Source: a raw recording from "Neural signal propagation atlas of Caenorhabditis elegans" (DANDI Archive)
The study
The authors activate single head neurons of immobilized, awake C. elegans one at a time with a cell-sized two-photon spot, usually about every 30 s, while imaging calcium across the head. They ask how activity passes between neurons and how this compares with the anatomical wiring.

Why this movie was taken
It is one of many recordings collected for the atlas, not chosen for what it shows, and may be uneventful. The worm is an L4 of strain AML462 (wild-type background), with nuclear GCaMP6s (brighter = more calcium) and the light-activated actuator GUR-3/PRDX-2 throughout its neurons. Left: fluorescence. Right: change from the first 7 s, orange up, blue down, saturating at ±100%. A ring marks the laser's aim from 3 s before a pulse, red during it. Pulses: RMDDR, 7.3-7.8 s; an unidentified neuron, 38.0-38.5 s. The excerpt covers 0-58.49 s at 2 volumes/s. Each frame is a maximum projection of about 25 planes, so depth is lost and nuclei can overlap. Motion and bleaching are uncorrected; movement gives paired orange and blue edges, and a flash only during a pulse can be artefact. Much larger blobs are probably not neurons. No scale; the view may be rotated or mirrored.

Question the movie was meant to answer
Does calcium change in the targeted neuron or in other neurons after each pulse, and if so where, when and in which direction?

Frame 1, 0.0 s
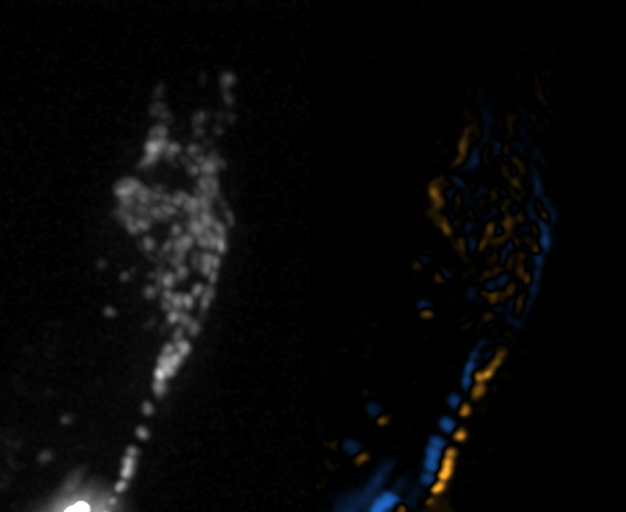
The worm's head nervous system is filmed here as neuronal nuclei, each loaded with GCaMP6s that reports how much calcium has reached the nucleus. The dense cluster is the head ganglia. The dark gap toward the nose probably holds part of the nerve ring, where neurites meet but carry no nuclear label. Farther back, the packed nuclei are probably the retrovesicular ganglion, leading into the single file of ventral cord motor neurons. The much larger, saturated body behind them is probably not a neuron.

Most C. elegans neurons signal with graded potentials through chemical synapses and gap junctions, and neuropeptides add slower, extrasynaptic routes. Light on GUR-3/PRDX-2 should depolarize the target and admit calcium. The first target, RMDDR, is a cholinergic head motor neuron involved in head bending, wired to other RMD and SMD cells, so the pulse asks whether its activity reaches them.

No pulse has been given yet, and the network is at its unstimulated baseline, with nuclei differing in brightness through expression, depth and resting calcium. Paired gains and losses flank the cord, and the head's two edges change in opposite senses, so the tissue sits slightly displaced from its average position over the first 7 s. No nucleus shows a convincing calcium change.

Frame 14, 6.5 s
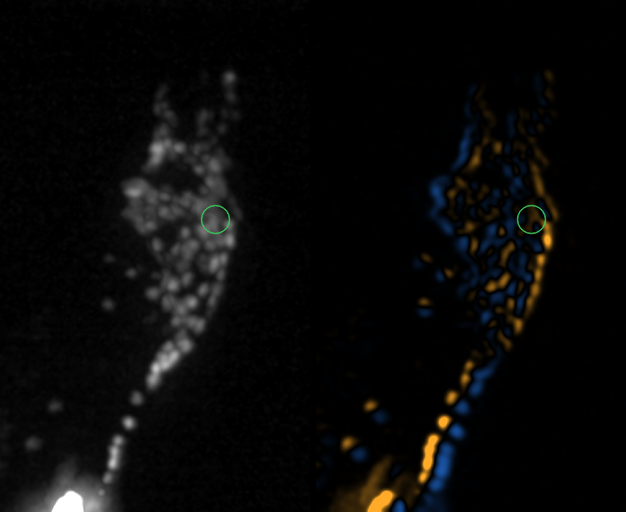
The worm is still at its pre-stimulus baseline, but its tissue is slowly bending. The ganglia have swung to one side while the ventral cord and the scattered nuclei behind them moved the other way, sliding toward the nose almost as far as they moved sideways, with little displacement near the suspected retrovesicular ganglion. The nose-most nuclei barely shifted, so this looks more like a neck flexion than rigid drift. Residual body-wall muscle contraction in this awake animal is a likely cause, though slow relaxation against its mount would look similar.

The paired gains and losses seen at the start shrank, then reappeared with opposite signs. That is expected when nuclei pass through their average position, and it supports the earlier reading of displacement. The strong gain along the cord has a matching loss beside it, so it is not evidence of motor neuron calcium entry.

The aim now sits over the crowded region containing RMDDR, but no pulse has fired. No nucleus shows a convincing calcium change, and continued bending will complicate the comparison after stimulation.

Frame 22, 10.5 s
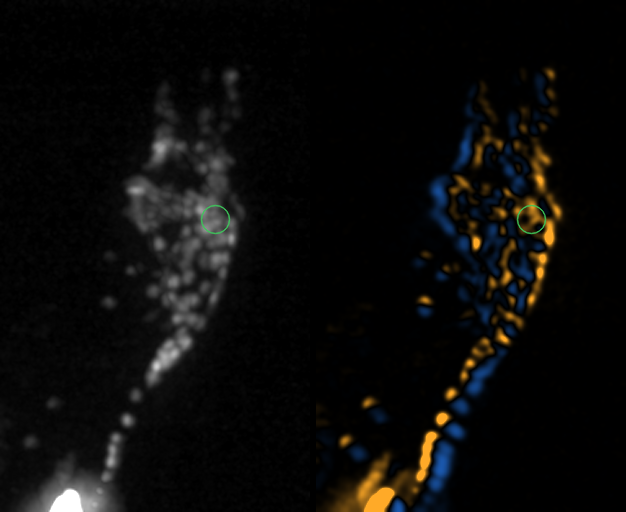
A neuron beside the target is the first to gain calcium after the RMDDR pulse. The target site itself flashes at 7.5 s, during the pulse, and is back near its earlier level by 8.0 s. Nuclear GCaMP6s decays more slowly than that, so the flash is probably laser-excited light. The change view still shows it at 8.0 s only because it averages neighbouring time points.

One nucleus on the nose-ward, inner side of the target, separate from it by about one nuclear width, starts to brighten near 9.5 s and reaches about 1.8 times its earlier level by 10.5 s. The tissue around it shifts by only a small fraction of a nucleus in this time, so bending cannot explain the rise. The flash spilled onto nuclei at the outer side of the target but not onto this one, which makes direct light less likely and recruitment by the stimulated cell possible. Depth is lost here, and RMDDR's own nucleus could also have been missed or misplaced, so its identity stays open. The target has so far gained only about 20%.

The cord creeps slightly further forward, mostly before 8 s. A nucleus across the ganglion brightens a little but was already raised before the pulse and has a loss beside it, so it is a weak candidate.

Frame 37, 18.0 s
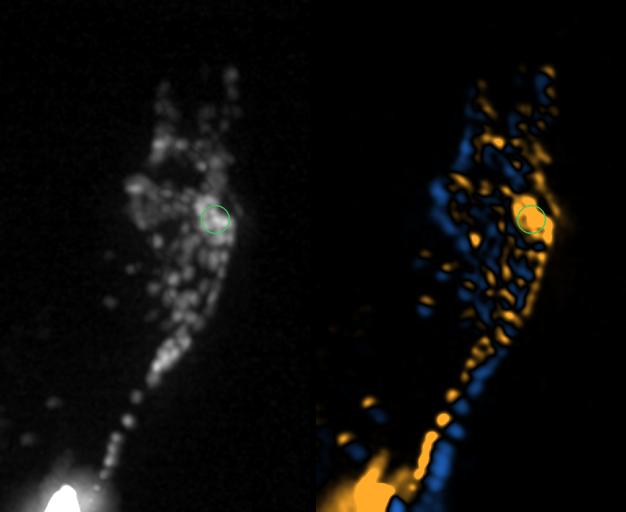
Calcium is now climbing in the targeted nuclei, well after their nose-ward neighbour. The neighbour finished its rise quickly, reaching about 2.3 to 2.4 times its pre-pulse level by 13 s and then staying level. The target climbs slowly instead, from about 1.3 times at 11 s to about 2.5 times at 18 s, and a nucleus on its outer side follows from about 12.5 s. The surrounding tissue moves little, so these are real gains in at least three nuclei with different time courses.

The slow climb could reflect GUR-3/PRDX-2 signalling that outlasts the light, or slow calcium entry into nuclei. RMD neurons can also hold a depolarized plateau after a stimulus ends [PMC6602206], which could sustain entry. The neighbour's earlier, steeper rise would fit excitation through a gap junction or synapse, with voltage spreading before calcium builds up in the target's nucleus, but direct light below the projection or spontaneous activity could also explain it. The outer nucleus caught part of the flash, so direct stimulation is possible there.

The gain at the nose-ward border of the nerve-ring gap comes from a row of nuclei sliding toward the nose, not from a brighter nucleus. The nose-most nucleus dims by about a quarter between 11 and 18 s, a possible inhibition but also a possible tilt. The remaining ganglia and cord show no convincing spread.

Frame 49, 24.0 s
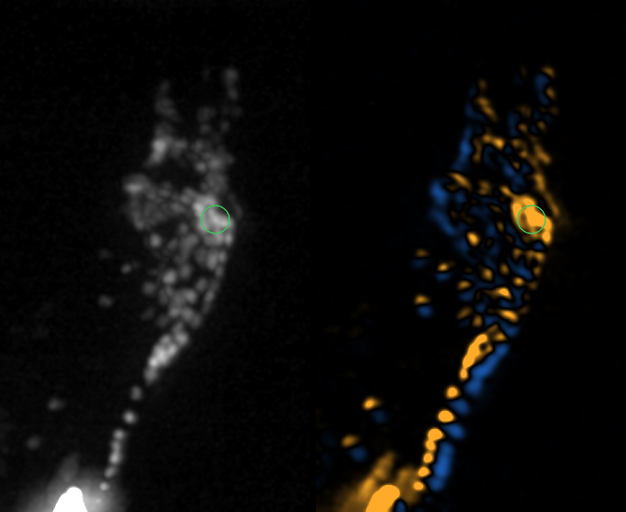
The targeted nuclei have passed their peak and are already clearing calcium, while their nose-ward neighbour stays on a plateau. The target falls from about 2.5 times its pre-pulse level near 18.5 s to about 2.1 times at 24 s, and the outer nucleus falls with it. The neighbour stays near 2.4 times. Pumps and exchangers are therefore probably outpacing entry in the target, but entry and removal remain balanced next door, so the two cells are not simply sharing one signal. The change view saturates and hides this difference.

The nose-most nucleus stays about 30% below its pre-pulse level while a nucleus just behind it hardly changes. This is a candidate for reduced activity, but the nose has also edged forward and may have tilted. No distant neuron brightens convincingly, and the candidate across the ganglion is nearly unchanged.

The worm flexes again, mostly after 22 s. The suspected retrovesicular ganglion swings sideways, and the rear cord nuclei and large body shift the opposite way. The ganglion's stronger gain has a matching deeper loss, so it marks movement, probably muscle-driven. As the tissue shifts, the gain along the outer edge behind RMDDR fades, so that part was probably displacement rather than recruited neurons.

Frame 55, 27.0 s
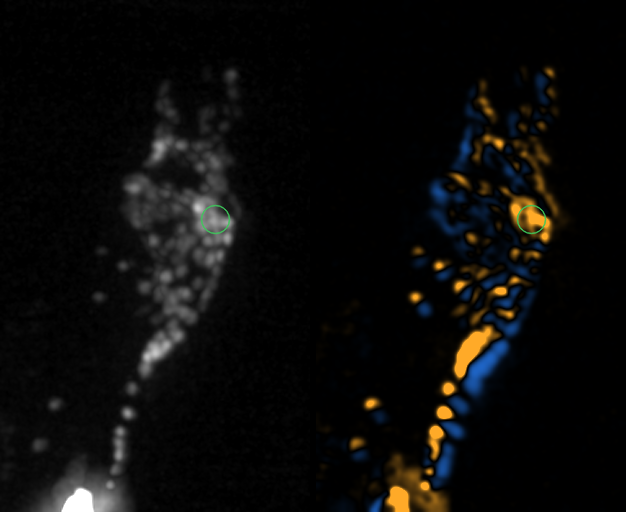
The targeted nuclei go on clearing calcium while their nose-ward neighbour still holds its full rise. The target falls from about 2.1 to 1.8 times its pre-pulse level between 24 and 27 s, and the outer nucleus keeps pace, but the neighbour stays near 2.4 times. This continues the split seen at 24 s, with removal ahead of entry in the target and the two still balanced in its neighbour. Bleaching cannot explain it, because cells this close would fade together. Nuclei across the ganglion dim slightly too, by more than those near the nerve-ring gap, so that change is not uniform bleaching either. The nose-most nucleus is still dim.

The worm keeps flexing smoothly. The suspected retrovesicular ganglion and the nuclei just nose-ward of it swing further to one side, while the rear cord and large body move the opposite way. The mid-cord between them moves little sideways but slides toward the nose. Opposed sideways shifts about a pivot, with shortening, again suggest muscle-driven bending, and their paired losses argue against cord neuron activation. No new responder is convincing.

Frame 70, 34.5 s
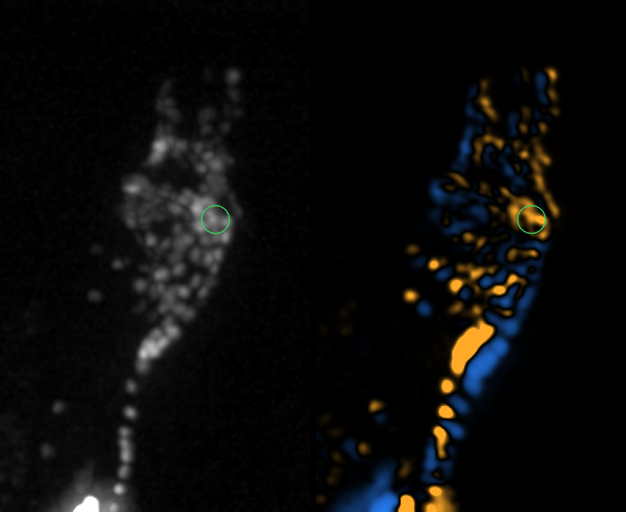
The target is well into its recovery, and its nose-ward neighbour has now begun to clear calcium too, but much more slowly. By 34.5 s the target has dropped to about 1.5 times its pre-pulse level, a third of its peak gain. The neighbour starts falling after about 28 s and still stands at about twice its earlier level. Pumps and exchangers probably now lead in both cells, with the neighbour either removing calcium more slowly or still receiving some drive. The change view makes the neighbour look weak, partly because the nuclei have shifted, yet it is the brightest nucleus left in this region.

The nose-most nucleus recovers most of its brightness by about 31 s, so its dip was reversible; the nose has meanwhile drifted back, so tilt remains a plausible cause. The ganglion across from RMDDR has dimmed by about a fifth since the pulse.

The worm's bend also deepens slowly. The suspected retrovesicular ganglion and nearby scattered nuclei edge farther to one side, while the rear cord and large body move the opposite way about a nearly still mid-cord. Their changes remain paired, so they fit muscle-driven flexion better than motor neuron activity. The next pulse will start while RMDDR's region is still raised.

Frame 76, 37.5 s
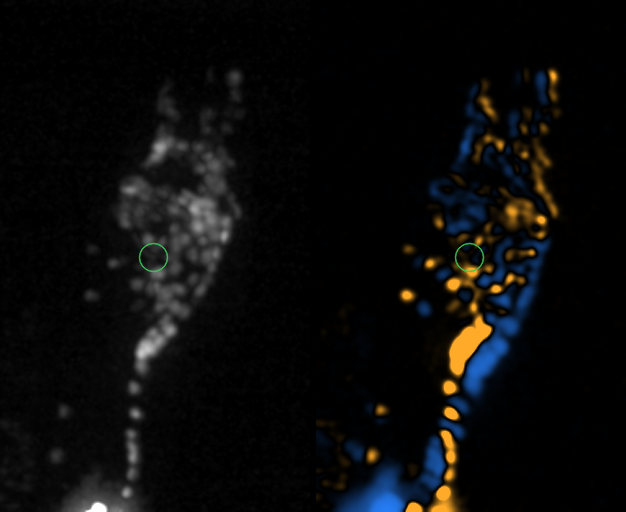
Thirty seconds after its pulse, RMDDR's site has lost most of its calcium gain, but the neighbour nose-ward of it is still nearly twice as bright as before. The target is at about 1.35 times its pre-pulse level, so little is probably still driving it. The neighbour has lost only about a third of its rise, so what looks like a weak remnant in the change view is really one cell with a long-lasting signal.

The aim moves by 35.5 s to the unidentified neuron, on the far side of the ganglion and farther back, but no pulse has fired. Its site is dim and mostly near its first-7-s level, with a gain already along its rear border, so a gain there later would not by itself show a response.

The worm's bend deepens. The suspected retrovesicular ganglion, the head ganglia and the scattered nuclei beside them move farther to one side, while the rear cord, the rear scattered nuclei and the large body move the other way, so this still looks muscle-driven. Nuclei across from RMDDR remain about a fifth dimmer than before the first pulse. Bleaching alone does not explain this, because nuclei near the nerve-ring gap have not dimmed; tilt or displacement is more likely than inhibition, which would need single-cell evidence.

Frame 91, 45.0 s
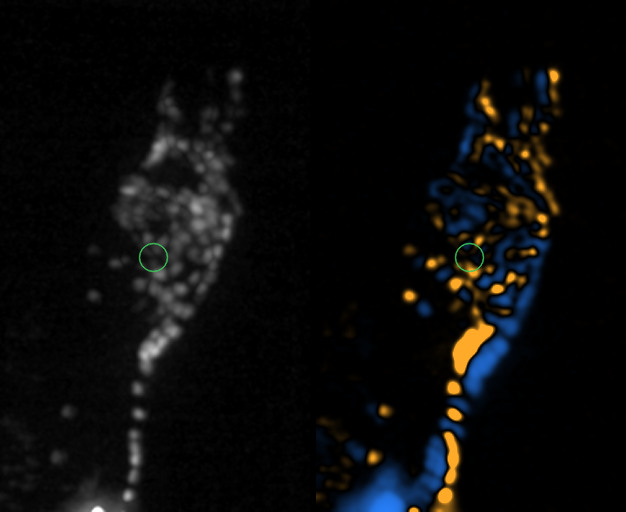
The second targeted neuron shows no convincing calcium response 6.5 s after its pulse. Its site brightens to about twice its level at 38.0 s, is weaker at 38.5 s and is back by 39.0 s. That brief flash matches the light period, as at RMDDR, and shows that the beam reached this spot rather than that calcium rose. Afterward the site stays at its earlier level, and the gain along its rear border hardly changes. The aim lies on a dim part of the ganglion, so the cell may carry little GCaMP6s or GUR-3/PRDX-2, the spot may have missed its nucleus, or its calcium rise may be too small to reach the nucleus visibly. RMDDR's site took several seconds to brighten clearly, so a late response remains possible.

No other neuron changes in a way that suggests a signal from this target. RMDDR's site is nearly back to its pre-pulse level, while its nose-ward neighbour stays at about 1.9 times and barely falls across the new pulse.

The worm's bend eases slightly at the suspected retrovesicular ganglion, which drifts partway back while the cord and scattered nuclei shift the same way. Their paired changes still indicate movement, probably from muscle or slow relaxation.

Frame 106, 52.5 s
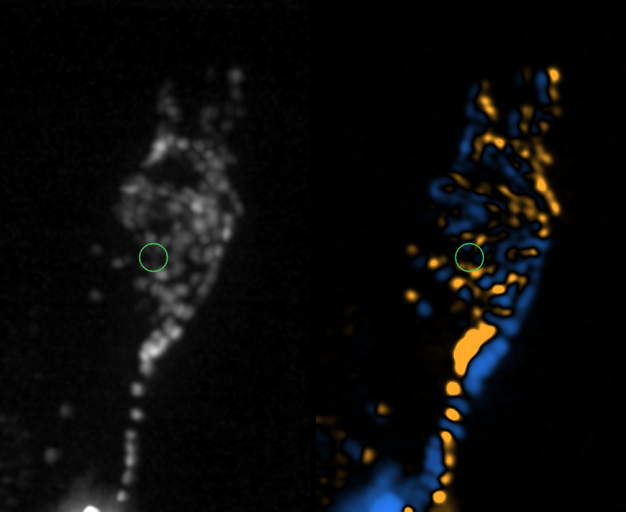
The second target still shows no convincing calcium response 14 s after its pulse. RMDDR's site was clearly gaining calcium by this point after its own pulse, so a similarly slow rise here now looks unlikely. The site stays dim and the earlier gain along its rear border persists little changed. This cannot separate a silent neuron from a missed or weakly expressing one, and no other neuron changes in a way that suggests a signal from it.

RMDDR's site is back at its pre-pulse level, about 45 s after its pulse. Its nose-ward neighbour is not: it remains the brightest nucleus there, at about 1.7 times its earlier level. The thin, alternating gains and losses around it are displaced nuclei, but this cell itself still holds calcium.

The worm's flexion is relaxing toward its starting posture. The rear cord and large body drift steadily to one side while nuclei beside the ganglion edge the other way, and the rear cord's gains and losses both shrink. The front nucleus of the single-file cord has been brightening slowly while those behind it dim. This graded, opposite change fits a tilt in depth better than motor neuron activity.

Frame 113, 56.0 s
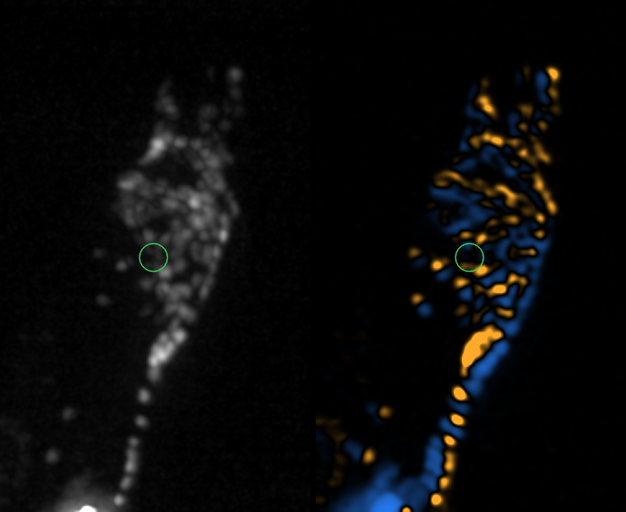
The worm's neck is straightening faster than before, and the tissue seems to be lengthening as it does. The suspected retrovesicular ganglion, which had swung far to one side, moves back toward its starting place, most quickly after about 55 s, and its gain and matching loss both narrow. The front cord nuclei and scattered nuclei move rearward with it, while the front of the head ganglia edges toward the nose. Such separation fits longitudinal body-wall muscle letting go of an earlier contraction, reversing the nose-ward slide of the cord that came with the deep bend, though passive recoil or tilt could contribute.

This stretch explains most of a strengthening band of gain across the front of the ganglia, where losses lie just behind it. The part beside RMDDR also contains the nose-ward neighbour, which has moved with the tissue and is still about 1.6 to 1.8 times its pre-pulse brightness. It is not rising again, so this is a leftover of the first response rather than renewed calcium entry.

The second target remains near its first-7-s level 17.5 s after its pulse, and no other neuron shows a convincing response.

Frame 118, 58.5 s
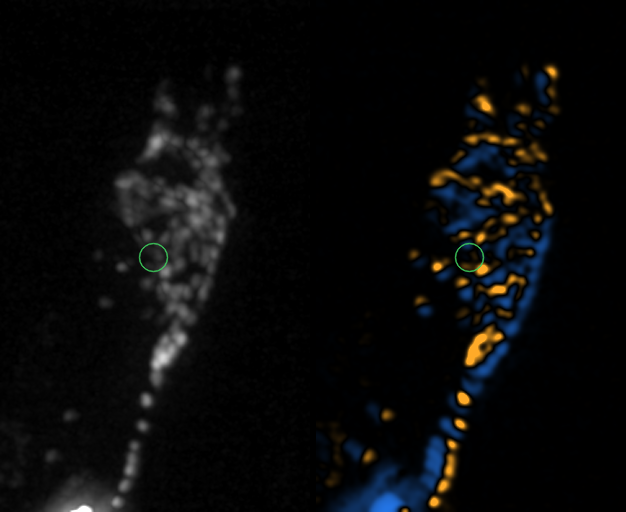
The worm's neck keeps straightening, and the head nervous system ends the recording without a new convincing calcium response. The suspected retrovesicular ganglion drifts farther back toward its starting place, so its gain and matching loss narrow again. The front cord nuclei slide rearward in step while the nose-most nuclei edge forward slightly, so the tissue is still lengthening. The nose-most nucleus dims a little again as it moves forward, as it did after the first pulse, which makes tilt a better explanation than inhibition for both dips.

The second target stays near its first-7-s level 20 s after its pulse, with the old gain along its rear border little changed. RMDDR's site had peaked about 11 s after its own pulse, so a comparable slow response is now unlikely, though a missed or weakly expressing cell cannot be excluded.

Overall, one small group of nuclei responded. The nose-ward neighbour rose first and fast and is still well above its pre-pulse level, while RMDDR's site and the nucleus outside it rose over several seconds and returned to baseline by about 50 s. Spread to the neighbour is possible but unproven, and no distant signalling or inhibition is established.

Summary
The worm's head neurons signal through graded potentials, synapses, gap junctions and neuropeptides, and nuclear GCaMP6s reports their calcium late and smoothed. Light on GUR-3/PRDX-2 should depolarize the target. Before the first pulse no nucleus changed convincingly, but the tissue was already bending.

After the RMDDR pulse (7.3-7.8 s), a flash at 7.5 s was gone by 8.0 s, so it was probably laser-excited light. A nucleus just nose-ward of the target then brightened steeply from about 9.5 s, reached about 2.4 times its earlier level by 13-15 s, held until about 28 s, and was still well above baseline at 58.5 s. The target climbed more slowly from about 11 s, peaked at about 2.5 times near 18.5 s, and was back at baseline by about 50 s. A nucleus outside it followed a similar course, starting near 12.5 s. The declines fit pumps and exchangers outpacing calcium entry.

The second site, pulsed at 38.0-38.5 s, flashed during the light and then stayed at its earlier level to 58.5 s. Throughout, the neck flexed, most strongly after 22 s, then straightened after about 55 s, probably through muscle contraction and release. This movement explains most gains along the cord and retrovesicular ganglion.

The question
The movie answers partly. After the RMDDR pulse, calcium rose at the target and in at least two adjacent nuclei, the nose-ward one first; the 10.5 s and 18.0 s frames show this best. By 37.5 s the target had lost most of its gain while the neighbour was still nearly twice as bright as before. Depth is lost, so which nucleus is RMDDR and whether the neighbour was driven by it or by light cannot be settled. One pulse cannot exclude spontaneous activity, but in two other worms of this dataset targets RMDVR and AQR also flashed, paused for a few seconds and climbed for several more, so the target's delay looks typical.

After the second pulse, no convincing change appeared at the target or elsewhere (45.0 and 58.5 s). Its site was dim, so a missed or weakly expressing cell remains possible.

No distant response or inhibition is established. The nose-most nucleus dipped by about a third and recovered by about 37 s, and nuclei across the ganglion dimmed by about a fifth; tilt could explain both.

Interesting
1. RMDDR's site kept gaining calcium for about 10 s after a half-second pulse. GUR-3/PRDX-2 signalling may outlast light, nuclear entry may be slow, or the RMD cell may hold a plateau potential [PMC6602206]. A similar climb in AQR makes an RMD-specific cause unnecessary. I am fairly sure of the timing, not the cause. Cytoplasmic GCaMP or a voltage reporter, plus sham pulses and an actuator-free strain, would help.

2. The nose-ward neighbour rose before the target, more steeply, and outlasted it, and the flash did not reach it. It may be coupled to RMDDR and more excitable, though it could have been lit at another depth. I am confident of the order, not of the link. Unprojected volumes with identified nuclei would name it; innexin or transmitter-release mutants could then test coupling.

3. The neck flexed most as RMDDR's site was declining from its peak and straightened after it cleared. RMDDR output could contribute, but bending began before its pulse and centred behind the ganglion, so a causal link is unlikely on this evidence. Repeated pulses with muscle calcium imaging and off-target controls would test it.

